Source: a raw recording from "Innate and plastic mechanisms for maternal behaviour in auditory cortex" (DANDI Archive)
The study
Isolated mouse pups emit ultrasonic distress calls, and virgin females can learn to retrieve them while co-housed with a mother and litter. The authors imaged excitatory or inhibitory neurons in female auditory cortex during tones, pup calls and tempo-morphed calls, to ask how much call sensitivity is innate and how experience and oxytocin shape it.

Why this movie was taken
It is one of many recordings collected across mice, co-housing stages and sounds, not chosen for its content, and may be uneventful. Mouse NV36 (C57BL/6), a pup-naive virgin, was imaged in vivo at baseline, before co-housing. The single grey panel shows a calcium indicator (type not recorded) in excitatory neurons; a cell brightens as calcium rises with firing. Calls with changed inter-syllable intervals were played, but sound times are not stored. The session label includes 61f and j1a, listed as a prototype and a non-prototype; their order is unknown. The clip is an excerpt (raw frames 359-592 of 820): 232 frames, about 0.26 s apart, 59.14 s. It has a 3-frame running mean (0.8 s), light smoothing, fixed contrast and gamma 0.85, with no motion or bleaching correction. Scale is not recorded; orientation may be rotated or mirrored.

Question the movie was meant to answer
Do excitatory neurons in a naive female's auditory cortex change in calcium signal while morphed pup calls are played, and if so, which cells and when?

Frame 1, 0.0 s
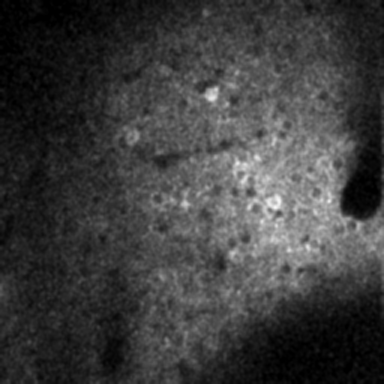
Excitatory neurons of the auditory cortex, probably in the upper layers, sit here in a dense felt of their own dendrites and axons. Sound reaches them from the thalamus and neighbouring cortical cells; when they spike, voltage-gated channels admit calcium, which the indicator reports as a brightening that outlasts the spikes. Local inhibition, unlabelled here, normally keeps firing sparse and brief. Because this female has no pup experience, the playback asks how much sensitivity to call rhythm her excitatory cells already have before co-housing and oxytocin can reshape it.

At the outset the network looks quiet or only sparsely active. A few somata stand out as bright rings around dark nuclei, as expected when the indicator stays in the cytoplasm, with the strongest ring in the central cluster. One cell beside a dark vessel segment is filled throughout, suggesting heavy indicator expression, possibly poor health, rather than necessarily firing. Many dark round spots are probably nuclei of weakly labelled cells or unlabelled cell bodies. Blood vessels exclude the indicator, leaving the thin dark branch and probably the large dark areas at the edge. A single frame cannot separate resting expression from activity; later changes in each cell will.

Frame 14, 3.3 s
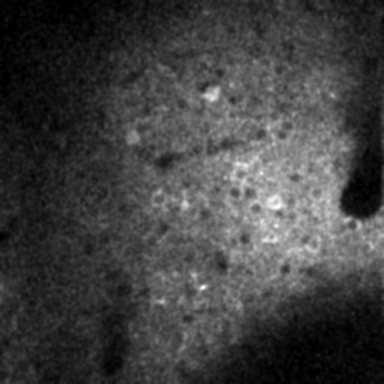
Calcium probably rises in a few fine processes while most somata stay steady, so the network shows no broad response. By 2.3 s a thin neurite has brightened beside the large vessel, and it is fading by 3.3 s. Small points of signal then appear in the lower tissue between 2.8 and 3.3 s. They are too small to be whole cell bodies, so they are probably stretches of dendrite or axon where spikes or synaptic input have opened calcium channels. They could be local responses to a call or spontaneous activity; without sound times the two cannot be separated.

The imaging plane also seems to have shifted slightly in depth: the isolated ring-shaped cell beyond the end of the thin vessel now looks filled, as when a plane grazes cytoplasm above or below the nucleus, and another ring has faded. Some new points, including those near the brightest ring, may therefore simply have come into focus. That ring cell itself stays steadily bright, which fits strong resting expression better than a new burst of firing.

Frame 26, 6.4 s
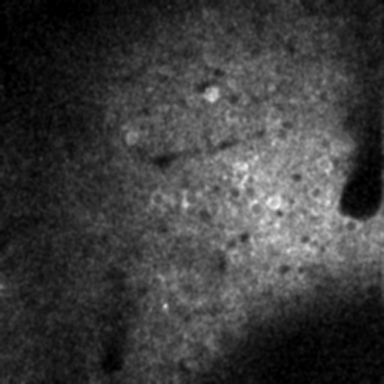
Calcium signals first stay scattered, then several distant structures rise together at 4.9-5.4 s, probably including one soma. The bright process in the lower tissue holds through 3.8 s and has nearly gone by 4.4 s, as expected once calcium is pumped out or buffered. At 4.9-5.4 s about eight separate sites light up within a few frames: the process below the large vessel's tip, active before at 2.6 s, a point and fine thread in the far upper tissue, a thin process in the dim tissue beside the lower vessel, and a soma-sized patch at the lower tissue margin. Such timing suggests a brief shared drive, perhaps a call or a spontaneous burst. Another point in the lower tissue follows at 5.9 s and is dimmer by 6.4 s.

The plane still drifts, since several rings change outline. But the brightest ring and its dark neighbours look much the same at 3.3 and 5.4 s, and the patch rises by about two thirds and then fades over the next second, so it is probably a neuron that fired briefly. Most other somata do not change.

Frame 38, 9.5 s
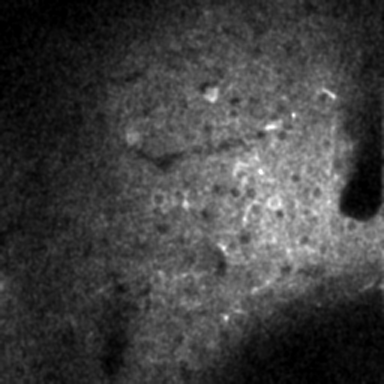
Calcium now probably rises in many neurites almost together, a change from the mostly scattered flashes before. Activity stays sparse through 7.4 s, and a thin curved process appears below the central cells at 7.9 s. By 9.0 s faint threads show near the large vessel and along the lower tissue margin. By 9.5 s these are stronger, joined by bright segments near the end of the thin vessel, a curved process beside the brightest ring cell, another by the small dark gap, and points in the lower tissue: about a dozen separate sites, where a quiet moment has one or none. Such near-coincidence suggests a shared drive, perhaps a call or a spontaneous or arousal-linked network burst. Most somata show no matching rise, so these processes may belong to cells outside the plane.

Movement contributes but is unlikely to be the whole cause. The brightest ring blurs at 8.4-9.0 s and then returns, and the filled cell changes outline. Yet the tissue passed through a similar plane near 2.3 s, and these neurites were dark then, which favours real calcium entry.

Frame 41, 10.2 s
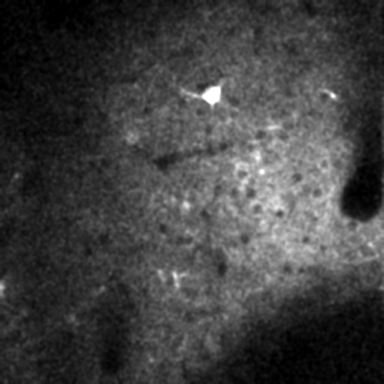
The filled excitatory neuron beside the dark vessel segment fires a burst, the clearest activity in a cell body so far. Its soma is little changed at 9.7 s, then brightens sharply by 10.0 s and reaches the top of the display range by 10.2 s, at least 60% above rest, with tapering processes lighting up on opposite sides. This fits spikes opening calcium channels in the soma and spreading back into the dendrites. The soma keeps its place, and earlier shifts of plane changed its brightness far less, so focus alone cannot explain the jump. The earlier suggestion of poor health now looks less likely, because the cell can produce a fast, large rise.

The burst falls inside a wider bout, in which about a dozen neurite sites are active and recruited in sequence: the segments near the thin vessel's end and beside the upper large vessel peak at 10.0 s and begin to fade as a branched process strengthens in the lower tissue. The brightest ring dissolves, so the plane did move, but most other somata stay unchanged. A call or a spontaneous event could drive the bout.

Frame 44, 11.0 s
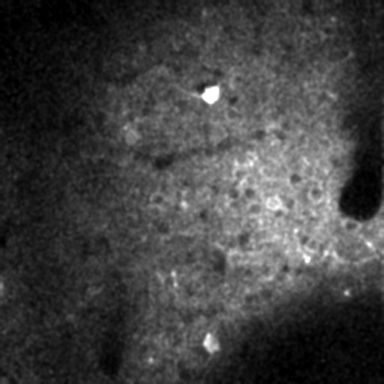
A second excitatory cell fires as the bout of activity reaches its widest point so far. At the lower tissue margin, a soma barely visible at 10.2 s appears by 10.5 s and reaches about two and a half times its resting signal at 11.0 s, in the place of the patch seen at 5.4 s, so this is probably the same cell firing again, more strongly. The plane moves at the same time, since nearby nuclei change outline and the central ring cells sharpen, but other planes have shown only a trace of this soma and its surroundings hardly brighten, so a calcium load is the better explanation.

The filled neuron stays at the top of the display range while its processes dim; thin dendrites can clear calcium sooner than a large soma, though they also leave focus easily. Neurites beneath the large vessel strengthen at 10.8-11.0 s as the branched process weakens, so recruitment is still passing from one set to the next, with about fifteen sites active at 10.8 s. That two somata and many neurites join within a second suggests shared drive; whether a call started it cannot be told.

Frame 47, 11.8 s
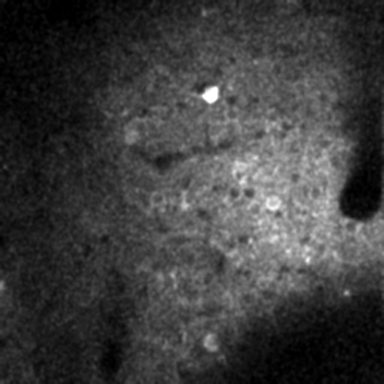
The lower-margin soma and the nearby neurites lose signal together as their brief calcium load is pumped out and buffered, and the bout of activity ends. The soma dims smoothly from 11.0 s, losing over half of its rise by 11.8 s. That steady fall, with a time constant near 0.8 s, fits clearance of calcium better than a jump in focus. By 11.8 s it shows a crescent of cytoplasm around a darker centre, probably its nucleus, so the plane also cuts the cell differently now. Indicator kept out of the nucleus argues against an unhealthy, filled cell.

The neurites beside the lower dark area fade over the same period, leaving one bright spot. Meanwhile the strongest central ring gets a cleaner outline, and a ring near the large vessel loses contrast, as a moving plane would produce. The filled neuron has just begun to fall from the top of the display range, so its calcium outlasts that of the smaller structures. No new cell fires. The common rise and common decline look like one shared event, whose trigger the movie does not report.

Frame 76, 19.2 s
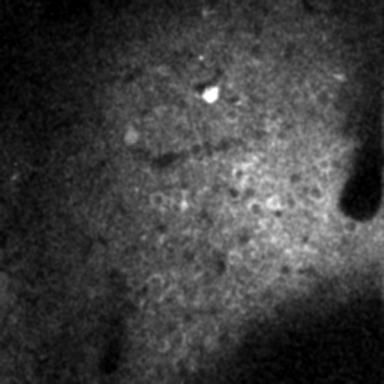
The filled neuron recovers partly from its earlier burst and then fires at least twice more, while the rest of the network stays sparse. Its soma has dimmed by 13.1 s and stays lower through 14.3 s, as expected if calcium is pumped out and buffered. It climbs again to a peak at 15.6-15.9 s, with a process lit on one side, falls back at 16.6-17.9 s, peaks once more near 18.7 s and is already dimming at 19.2 s. Each rise starts before the last load has fully cleared, so the signal stays above its original level throughout. Repeated rises and falls argue further against a cell permanently overloaded with calcium. The central rings sharpen and blur over the same period, but such shifts moved the soma's signal far less before the first burst.

The lower-margin soma has largely faded by 13.1 s and stays dim, though a faint disc remains at its place at 19.2 s. That fits a brief calcium rise at 10.5-11.0 s, now over. At 19.2 s small neurite signals appear beyond the filled cell and beside the upper part of the large vessel, but most somata show no matching rise, so there is no population-wide response.

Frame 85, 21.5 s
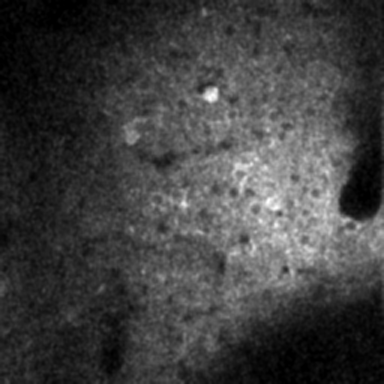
The filled neuron probably comes down from its latest calcium rise, with no other soma clearly taking over. Its soma is less bright by 20.0 s and stays below its 19.2 s level through 21.5 s, as expected if spiking has eased and calcium is being pumped out and buffered. The neurite signals beyond it and beside the upper large vessel fade over the same first second, but separate axons or dendrites could produce them.

The plane also moves, so these falls are not purely calcium. Rings in the lower tissue lose their outlines, the brightest central ring becomes a patch, and the isolated cell beyond the thin vessel's end gains a curved extension by 21.5 s, probably a process or neighbouring cytoplasm entering focus. Faint threads appear near the lower dark area at 20.5 s and largely fade by 21.5 s, perhaps a brief neurite signal. Nothing here suggests a shared response to calls.

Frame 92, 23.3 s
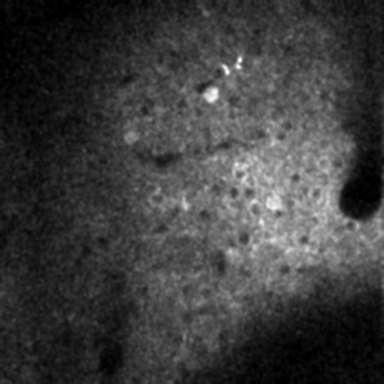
A neurite or small group of neurites near the filled neuron probably takes on a large calcium load, the strongest signal yet outside a soma. Nothing stands out there at 22.0 s, but by 22.5 s short, beaded segments are intensely bright, and they stay so through 23.0 s before thinning and dimming slightly by 23.3 s. The gaps suggest a dendrite or axon weaving through the plane, with calcium entering during spikes or strong local input. They may belong to the filled neuron, but no continuous link is visible and its soma brightens only slightly at 22.8-23.0 s, so a neighbour's process is equally possible.

The plane also shifts between 22.0 and 22.5 s: the isolated cell loses its curved extension, which was therefore probably a focus effect, and the central ring sharpens. Movement may have helped reveal the segments, but similar planes earlier did not show them this bright. Other somata show no clear matching rise, so this looks local rather than a shared call response.

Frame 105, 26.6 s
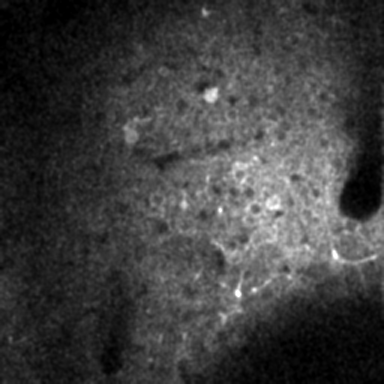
Calcium rises in a group of neurites along the lower tissue margin, and in a small body at the far upper edge, after about two seconds with little activity. The beaded segments near the filled neuron fade smoothly and are close to rest by 24.3 s, as expected when a calcium load is pumped out.

At 26.1 s a curved process by the small dark gap and beaded threads near the lower dark area appear together, the same set that lit up at 9.5 s. By 26.6 s one thread ends in a much brighter knot, while a long process beneath the large vessel and a point among the central cells also light up, about eleven separate sites in all. A small body with one side process near the far upper edge starts to brighten in the same frames; it could be a grazed soma or a thick dendrite. The isolated cell's curved extension returns, a sign of depth movement, yet comparable planes in between left these neurites dark. A set that returns together is probably either the branches of one neuron or cells sharing input. A call trigger remains unproven.

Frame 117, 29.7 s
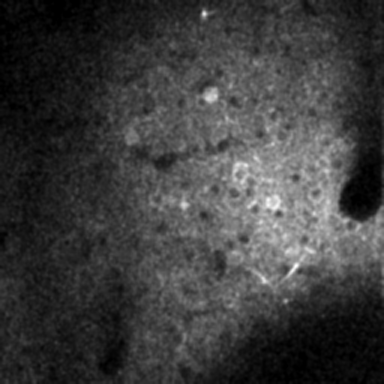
A neurite beneath the large vessel goes through a full calcium rise and recovery, while the small body at the far upper edge takes on the largest relative load seen so far. The neurite's knot and long, curved process peak at 27.1 s. The thin process dims sharply by 27.6 s and is gone by 28.2 s, while the thicker knot fades more gradually and is nearly lost by 29.2 s. Thin processes have more membrane per volume, so pumps can clear them sooner, and this graded fall over about two seconds fits calcium removal better than a single jump in focus. The knot in the lower tissue fades over a similar time.

The body at the upper edge peaks at 27.4-27.6 s, over three times its resting signal, with its side process lit, and then declines slowly but is still bright at 29.7 s. Its slower fall suggests a thicker compartment or continued firing. It rises with the neurites, so shared input is possible.

At 29.7 s two straight segments, absent at 29.2 s, light up in a V near the lower dark area, newly active dendrites or axons. The ring-shaped somata show no matching rise, so a call response remains unproven.

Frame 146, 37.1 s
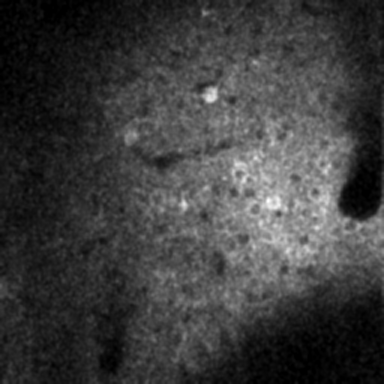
Calcium activity passes from one set of neurites to another, then subsides, while most excitatory somata stay steady. The two segments forming the V are still lit at 31.0 s and gone by 32.3 s. Having switched on together and faded together, they are probably branches of one cell or share an input, though no junction is visible. The central rings blur at 32.3 s, but by 34.6 s they look much as they did at 29.7 s and the V remains dark, favouring a real calcium fall. The small body at the far upper edge rises slightly again near 30.7-31.0 s and returns to rest by about 33 s, so it probably fired a second time.

A long process beside the large vessel, at most faint at 32.3 s, is bright at 33.3-33.8 s along with a separate point in the lower tissue. By 34.6 s only a trace of the process remains, consistent with brief calcium entry and clearance. A short thread and point among the central cells follow at about 35.3 s. The filled neuron stays at its resting level throughout, and by 37.1 s the field is quiet. A shared call response remains unproven.

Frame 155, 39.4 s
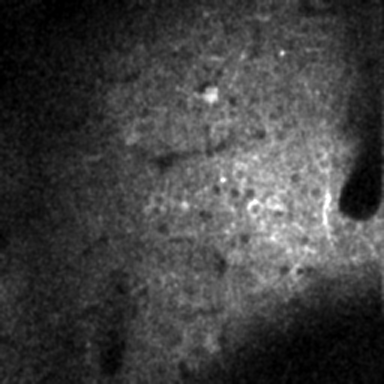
Calcium rises in a few neurites, and then an excitatory ring cell next to the brightest central cell fires as a wider bout begins. Four small points light up together among the central cells at 38.4 s, hold through 38.9 s and are faint by 39.4 s. They could be one dendrite or axon weaving through the plane, or several with shared input. Nearby rings keep roughly their outlines as the points appear, which favours real calcium entry.

The ring cell is at rest through 38.9 s, then its rim brightens within two frames, about 35% above rest by 39.4 s. The brightest ring beside it does not change in step, and this cell stayed within a few per cent of rest in similar planes earlier, so it probably fired rather than came into focus. The indicator stays out of its nucleus, as in a healthy cell. By 39.4 s a long process beside the large vessel is bright, probably the one seen at 33.3 s activated again, a point lights up in the far upper tissue, and the filled neuron begins to rise; about eleven sites are active. The plane shifts too, and a call trigger remains unproven.

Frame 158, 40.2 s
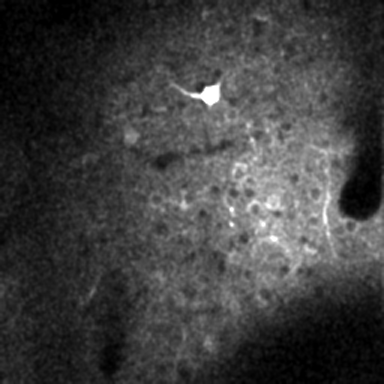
The filled neuron fires its strongest burst yet, within the broadest shared rise so far. From 39.4 to 40.2 s its soma climbs to the top of the display range and widens into an angular body, with a long tapering dendrite on one side and a short stub opposite, as spikes spreading back into the dendrites would produce. The plane does move: the brightest ring opens into a faint crescent, new nuclei come into view and the isolated cell becomes a disc. But comparable planes earlier left this soma near rest, so movement can account for only a small part of the rise.

At 39.7 s the ring cell beside the brightest one reaches its peak, the soma at the lower tissue margin brightens by about half for the third time, and some sixteen separate sites are active, including the point in the far upper tissue that accompanied that soma at 5.1 s. By 40.2 s the ring cell has nearly recovered. The long process beside the large vessel dims from its peak yet shows a longer, branching course, and a beaded thread appears near the thin vessel. Three somata and many neurites rising within half a second suggests common input; a call, arousal or a spontaneous burst could supply it.

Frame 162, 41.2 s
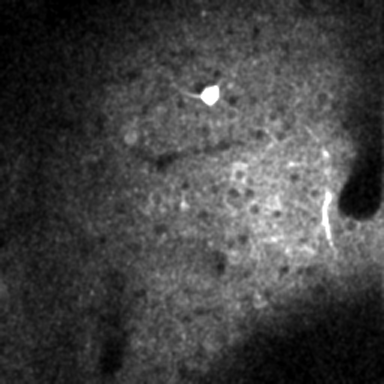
The process beside the large vessel takes on a fresh, larger calcium load. It dims slightly at 40.5 s, then brightens from 40.7 s and is intense along its lower stretch by 41.0-41.2 s, while a knot lights up further along its course. Its thickness and smooth, continuous path suggest a dendrite, in which a burst of spikes or strong synaptic input would open calcium channels along its length. Because the same stretch was already visible when dim, real calcium entry is more likely than mere appearance in focus. If this is the process lit at 33.3 and 39.4 s, it is being activated repeatedly.

Depth movement still contributes: the side branch seen at 40.2 s vanishes, the central ring closes around its nucleus again, and the filled neuron's dendrites fade while its soma stays too bright to judge. The central points fade as the process rises. About ten separate sites are active at 41.2 s, among them a segment between the central cells and the large vessel and a patch at the lower tissue margin, so this is a second, smaller shared rise rather than one process alone. The ring cell that fired at 39.4-39.7 s is back at rest, so the same cells are not simply repeating.

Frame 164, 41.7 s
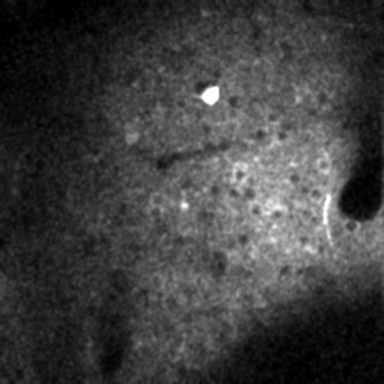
The process beside the large vessel is probably starting to clear its calcium load, though a change in depth accounts for part of the loss. Its upper knot and the thread beyond it fade first, by 41.5 s, while the lower stretch stays intense; by 41.7 s that stretch has thinned and dimmed along its length but is still the brightest neurite. If spiking or synaptic input has stopped, pumps and buffers would lower calcium over this time, and faster in thin parts than in thick ones. However, a ring-shaped cell comes into view where the knot was, the thin vessel sharpens and the filled neuron's dendrite shrinks to a stub, so the upper part may simply have left the plane.

The central ring keeps much the same outline, so the shift is probably modest there. One small point to the side of the central cells stays bright as others fade, and no soma shows a clear rise, so the activity still looks local.

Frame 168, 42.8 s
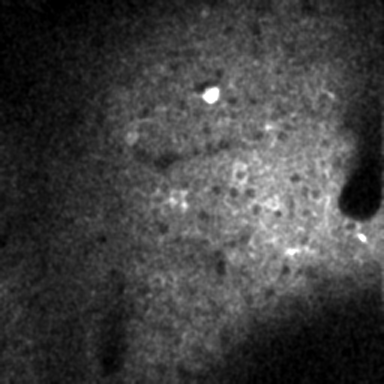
The process beside the large vessel clears most of its calcium load, then several distant neurites light up almost together. Its lower stretch dims step by step from 41.7 s and is only a faint line at 42.8 s. It keeps the same course while the central ring and its dark neighbours hold their outlines, so this gradual fall fits pumping and buffering better than loss of focus.

At 42.5 s a short segment below the large vessel's tip and another below the central cells begin to show. By 42.8 s both are bright, joined by a segment near the thin vessel's end, a cluster around the persistent point and a weaker segment beside the upper vessel. The segments near the thin vessel's end and beside the upper large vessel are the pair that lit up together at 9.5-10.2 s, so they are probably branches of one neuron or axons with a common source; the others suggest wider shared input, perhaps a call, an arousal change or a spontaneous burst. Depth did move: the ring near the vessel fades and the thin vessel breaks up. Yet the central cells look alike at 42.5 and 42.8 s, favouring real calcium entry. No soma clearly joins.

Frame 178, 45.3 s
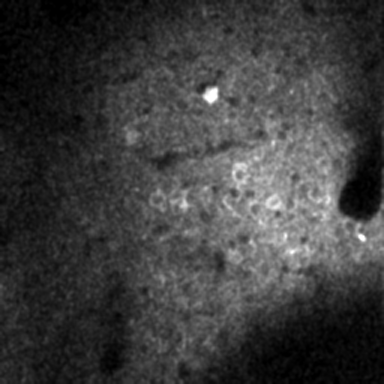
The group of distant neurites completes a brief shared calcium rise. At 43.3 s the segment beside the upper vessel, the one near the thin vessel's end and the cluster around the persistent point are all brighter, while the segment below the central cells stays strong; about nine separate sites are active. They dim slightly by 43.5 s and largely fade by 44.0 s, leaving the persistent point. The plane shifts at 44.0 s, but by 44.5 s the central nuclei lie much as they did at 42.8 s and the neurites remain weak, so calcium clearance explains much of the loss. The spot beneath the large vessel's tip, which switched on at 42.5 s, stays bright for longer, so that stretch is probably still being driven or clears calcium slowly.

The filled neuron comes off the top of the display range by 44.5 s and then rises a little by 45.3 s, so its calcium outlasts that of the neurites. At 45.3 s several somata show sharp rings around dark nuclei, including the brightest central cell and one beside the persistent point. Their simultaneous sharpening fits a focus shift better than firing. No other soma clearly follows the neurites, and a call trigger remains unproven.

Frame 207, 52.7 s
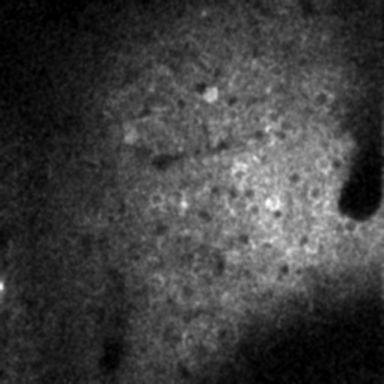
The filled neuron clears the calcium left from its burst at about 40 s, and the network returns to sparse activity with one brief exception. Its soma dims from 45.3 s, is back at its resting level by about 48 s and stays there to 52.7 s. Central cells change outline throughout, yet the soma stays low across these different planes, so reduced spiking and calcium removal explain the fall better than focus alone.

The spot beneath the large vessel's tip gives way to a brighter neighbouring stretch by 46.3-46.6 s and is gone by 47.9 s. At 48.4 s a fine thread in the far upper tissue, a point in the lower tissue, and the pair of segments near the thin vessel's end and beside the upper large vessel light up together for less than a second. This is the third joint appearance of that pair, after 9.5-10.2 and 42.8-43.5 s, as expected if both belong to one neuron or share a source. An intense spot appears at the tissue edge by 51.5 s and persists; being cut off there, it could be a neurite or part of a soma. The ring beside the brightest central cell becomes a patch, probably through depth movement. Nothing can be tied to a call.

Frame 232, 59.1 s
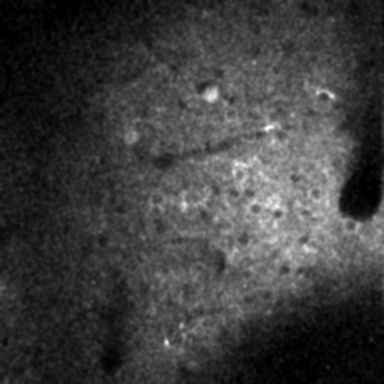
Calcium again rises in scattered neurites rather than across the somata, and the clip closes with several lit together. The edge spot dims sharply by 53.8 s. At 54.0-54.3 s short segments beside the brightest ring cell and a point beyond the thin vessel's end light up together. By 54.8 s they give way to two short segments beside another central ring cell and a point in the far upper tissue, which are gone by 55.8 s; activity thus passes from one set to the next within a second. The thread below the large vessel's tip, active several times before, returns at about 57.1-57.9 s. At 59.1 s an arc curving past a dark nucleus beside the upper large vessel and a segment at the thin vessel's end appear together for the fourth time, with beaded threads in the lower tissue. The central nuclei look much alike at 54.8 and 59.1 s, yet different neurites are lit, which favours real calcium entry over focus alone.

Shared input, perhaps a call or a spontaneous burst, could recruit the last group, but its recovery is not recorded. The filled neuron stays near rest. Overall, this naive cortex shows mostly neurite-level activity gathered into bouts that draw in a few somata, with no population response that can be tied to calls.

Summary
Excitatory neurons in auditory cortex receive sound-driven input from the thalamus and neighbouring cells. When they spike, or their dendrites are strongly driven, calcium enters and is then pumped out or buffered; unlabelled inhibition normally helps keep this firing sparse. In this naive female most somata stayed steady for 59 s. The filled neuron beside the dark vessel segment burst at 10.0-10.5 s, rose again at about 15.7 and 18.7 s, burst most strongly from 39.7 s and was back at rest by about 48 s. A soma at the lower tissue margin rose at 5.4 s, strongly at 11.0 s and weakly at 39.7 s, and a ring cell beside the brightest one rose by about 40% at 39.2-39.7 s. A small body at the far upper edge reached over three times its resting signal at 27.6 s and recovered by 33 s. Most other changes were in neurites, and they gathered into bouts: about 15 separate sites were active at 10.8 s, 11 at 26.6 s, 16 at 39.7 s, 10 at 41.2 s and 9 at 43.3 s, against one in a typical frame. The imaging depth wobbled, but similar planes at other times left these cells and neurites near rest, so most of the large changes are real calcium signals.

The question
The movie answers this partly. Calcium signals do change during the recording. The filled neuron (10.0, 39.7 s), the lower-margin cell (11.0 s) and the ring cell (39.4 s) are the clearest somata, and the processes beneath the large vessel (26.6-29.2 s) and beside it (40.7-42.8 s) are the clearest neurites. Whether calls caused any of this is not answered, because sound times are missing and no event can be matched to a syllable rhythm. No population-wide somatic response appears. That alone does not show insensitivity to calls: in awake rat auditory cortex, sounds typically drive high firing in fewer than 5% of neurons at any instant (PMC2214813), and small responses could be hidden by movement and averaging.

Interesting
1. The same neurites lit up together again and again: the segments near the thin vessel's end and beside the upper large vessel at 9.5-10.2, 42.8-43.5, 48.4 and 59.1 s, and the process by the dark gap with the beaded threads at 9.5 and 26.1 s. Both groups also rise together in another recording of this field. They are probably branches of one neuron each; sibling tuft branches of layer 5 cells in visual cortex are almost perfectly correlated (PMC6974354). Axons or cells with common input remain possible. Sparse labelling with fast two-plane imaging could trace each group to its soma.

2. The filled neuron lacks a clear dark nucleus, yet it rose and recovered several times, and it bursts in the other recording too. Real firing is well supported, so it is probably an unusually active cell, although heavy indicator expression could have altered it. Its peaks exceed the display range, so their size is unknown. Targeted patch recording would test its health and spiking.

3. Activity came in bouts that drew in separate neurites and, at 10-11 and 39-40 s, two or three somata within about a second. Sensory, arousal or neuromodulatory input could do this, as could spontaneous network events. Confidence that the bouts are real is fairly high, but confidence about their cause is low. Tracking pupil and movement during silence and timed calls, with depth correction, would distinguish these.

